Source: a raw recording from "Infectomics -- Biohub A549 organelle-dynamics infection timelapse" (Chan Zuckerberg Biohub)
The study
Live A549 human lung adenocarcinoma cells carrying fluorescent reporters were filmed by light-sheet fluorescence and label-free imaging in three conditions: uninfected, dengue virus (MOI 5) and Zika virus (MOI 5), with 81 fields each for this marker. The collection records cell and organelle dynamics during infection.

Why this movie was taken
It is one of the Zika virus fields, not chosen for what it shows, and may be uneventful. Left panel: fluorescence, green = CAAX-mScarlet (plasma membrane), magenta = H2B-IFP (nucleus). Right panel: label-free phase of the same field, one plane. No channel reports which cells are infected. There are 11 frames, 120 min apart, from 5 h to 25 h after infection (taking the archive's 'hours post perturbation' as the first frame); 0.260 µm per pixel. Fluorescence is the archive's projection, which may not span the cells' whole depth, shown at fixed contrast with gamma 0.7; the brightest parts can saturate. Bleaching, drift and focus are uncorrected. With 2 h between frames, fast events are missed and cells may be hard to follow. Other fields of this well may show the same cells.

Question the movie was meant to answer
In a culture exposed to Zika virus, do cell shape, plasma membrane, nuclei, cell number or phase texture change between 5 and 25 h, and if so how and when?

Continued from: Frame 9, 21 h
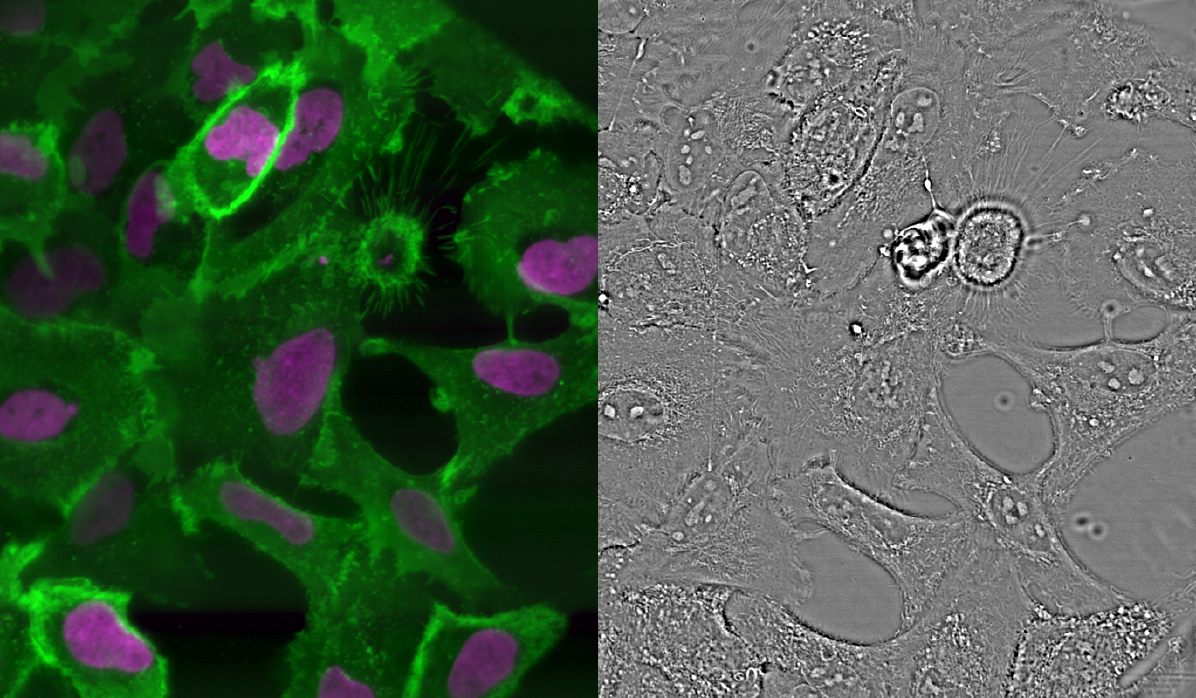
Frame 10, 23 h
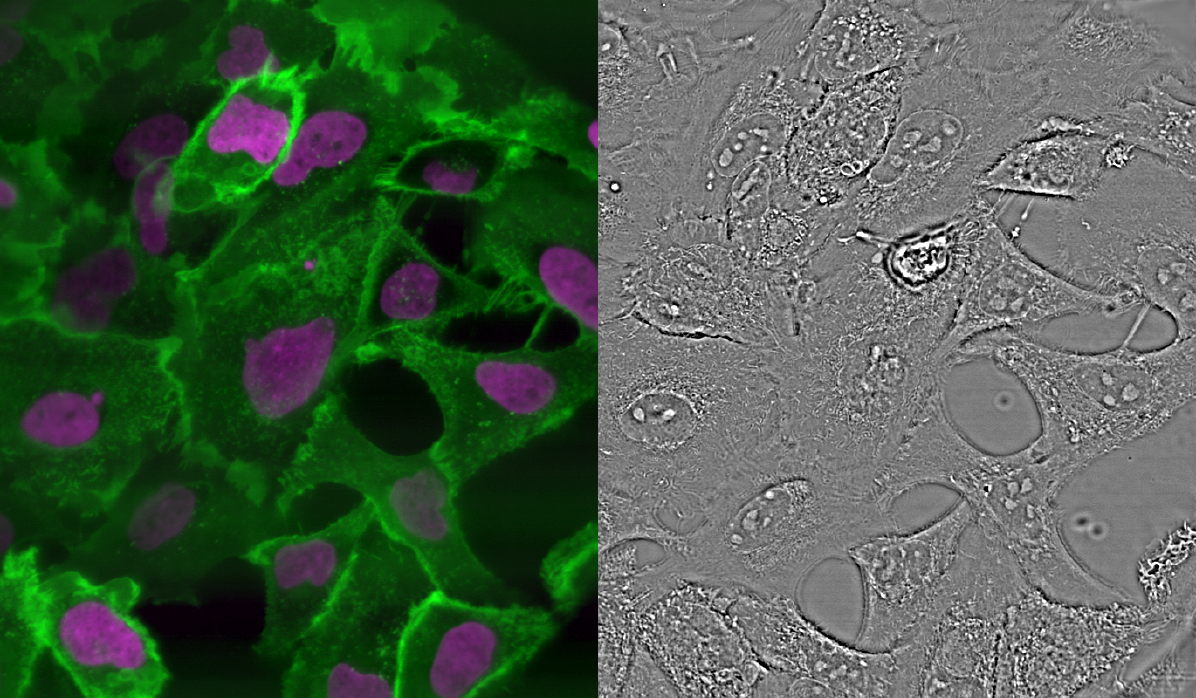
The cell that rounded at 21 h has almost certainly completed the film's third division, which settles that note's doubt in favour of mitosis over early death. Two spread cells with small, similarly bright H2B nuclei about 31 µm apart now occupy its footprint. Nucleoli are visible in phase in at least the lower one, so mitosis, cytokinesis and re-entry into interphase all fitted within about 2 h. CAAX-mScarlet puncta lie beside or over each nucleus, possibly Golgi–endosome membranes regrouping after mitosis.

By respreading, the daughters have recovered much of the substrate exposed by rounding. The upper one has joined the sheet, and the lower one interlocks finger-like processes with the bright-nucleus cell, leaving a smaller gap between them.

The apoptotic remains persist at about 15 µm, with more membrane rings beside them, perhaps a neighbour's engulfment vesicles or debris. Further down, one of the first division's daughters has crawled about 17 µm away from its sister into open substrate and become triangular, opening a new gap behind it. With division and respreading still normal, I see no distinctly viral change.

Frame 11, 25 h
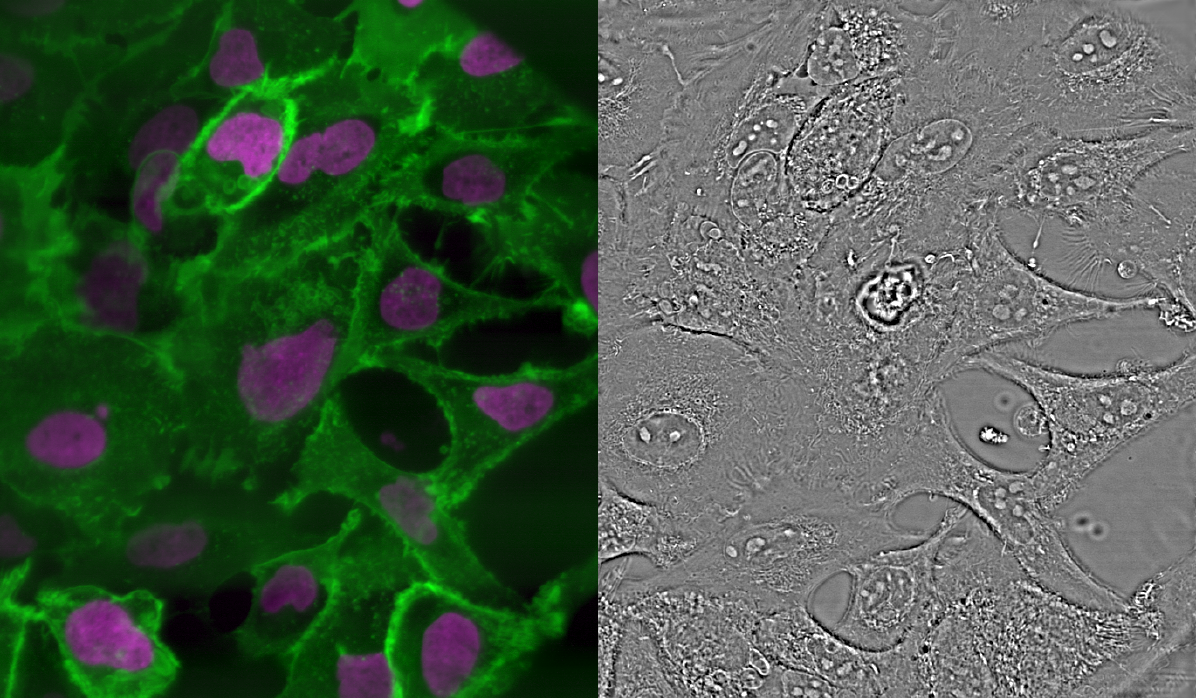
The third division's daughters have matured into ordinary interphase cells. The upper one has flattened from a compact, frilled body into a thin sheet cell, with a larger nucleus and several nucleoli in phase, fitting G1 growth and renewed adhesion. The lower daughter has lost its interlocked contact: the bright-nucleus cell moved about 11 µm away, the tether is gone, and the daughter now ends in a long arm tipped by a membrane knot. Below, the triangular daughter of the first division has crept on about 8 µm, narrowing the gap ahead of it.

The apoptotic remains have shifted about 13 µm while nearby nuclei barely moved, favouring debris on top of the cells over engulfment. A refractile fragment with faint H2B, perhaps shed from them, now lies in an open gap.

The oval bright-H2B cell still holds a few ring-like vesicles beside its nuclear notch, two of which were already there at 23 h, plausibly endocytic and too few to call viral vacuolation. Over 20 h, three divisions and one death show no field-wide cytopathic effect, though without an infection marker the cells could be uninfected or infected without visible damage.

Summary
A549 epithelial cells pull on adhesions, push out ruffled lamellae and trade contacts, so individual migration and division gradually turn a loose group into a sheet. From 5 to 11 h the cells mainly crawled and rearranged, and one that blebbed at 9 h was smooth and ruffled again by 11 h. A three-armed cell rounded at 11 h, held by retraction fibres and with H2B already in two faint patches, and by 13 h had almost certainly divided. A second cell divided by 15 h. A third, probably the crescent-nucleus cell of 9–11 h, rounded at 21 h and had two spread daughters by 23 h. All three pairs returned to interphase.

One sheet cell died between 15 and 17 h, probably by apoptosis; it had carried a vacuole at 9 h and refractile perinuclear granules at 11–13 h. Neighbours covered much of its space by 19 h, though that cover loosened when the third mitotic cell rounded. By 25 h large open areas had become small gaps. Nuclei in view rose from about 14 to 21, while divisions and the death add only two, so most of the increase reflects cells moving into view.

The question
The movie answers this partly. Shape, membrane, nuclei, cell number and phase texture all changed, but mostly as expected from migration, division and crowding. The clearest frames are 5 versus 25 h for spreading and density, 11–15 and 21–23 h for rounding and division, and 17 h for the death. Granules were somewhat more refractile around some nuclei from 11 h, and ring-like vesicles appeared in one cell by 23 h, but neither formed a field-wide trend. I saw no general rounding, vacuolation or wave of killing in this field. Three uninfected fields from another well also show mitotic rounding, large nuclei and, in one cell, a growing vacuole, with at most one doubtful death. Two other Zika fields of this well hold at least three and four clusters of apoptotic-looking remains from 17–19 h onward, so this field may be a quiet sample. That hints at more death with Zika, but one well per condition, the sparser Zika fields and the lack of an infection marker mean a Zika effect cannot be assigned.

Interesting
1. The fan-shaped cell's nucleus, the same one throughout, doubled in area from about 21 by 13 µm at 5 h to 29 by 19 µm at 25 h without dividing. Its summed H2B rose by about a quarter from 15 to 21 h while the neighbouring nucleus faded, and the third dividing cell showed a similar rise before mitosis, so S/G2 growth fits better than flattening alone; infection could also contribute. I am sure of the enlargement and unsure of its cause. Nuclear volume, a FUCCI reporter and viral antigen staining would separate these.

2. A very bright-H2B cell that entered view at 13 h became compact and oval by 19 h, with a deeply notched nucleus; it overlaps a neighbour at 19–25 h and has vesicles near the notch at 23–25 h. It may be climbing over neighbours while Golgi–endosome membranes indent its nucleus. Viral membranes are possible, but a similar notch in another cell at 5 h makes that less likely. Overlap is fairly clear, the rest speculative. Depth stacks with Golgi, endosome and NS3 or dsRNA labels would help.

3. The dead cell's remains compacted from about 37 to 15 µm yet persisted for at least 8 h, shifting over the sheet, perhaps because epithelial clearance is slow. Persistence is clear, but engulfment is unresolved. Annexin V and a pH-sensitive phagosome reporter could test it in infected and uninfected cultures.

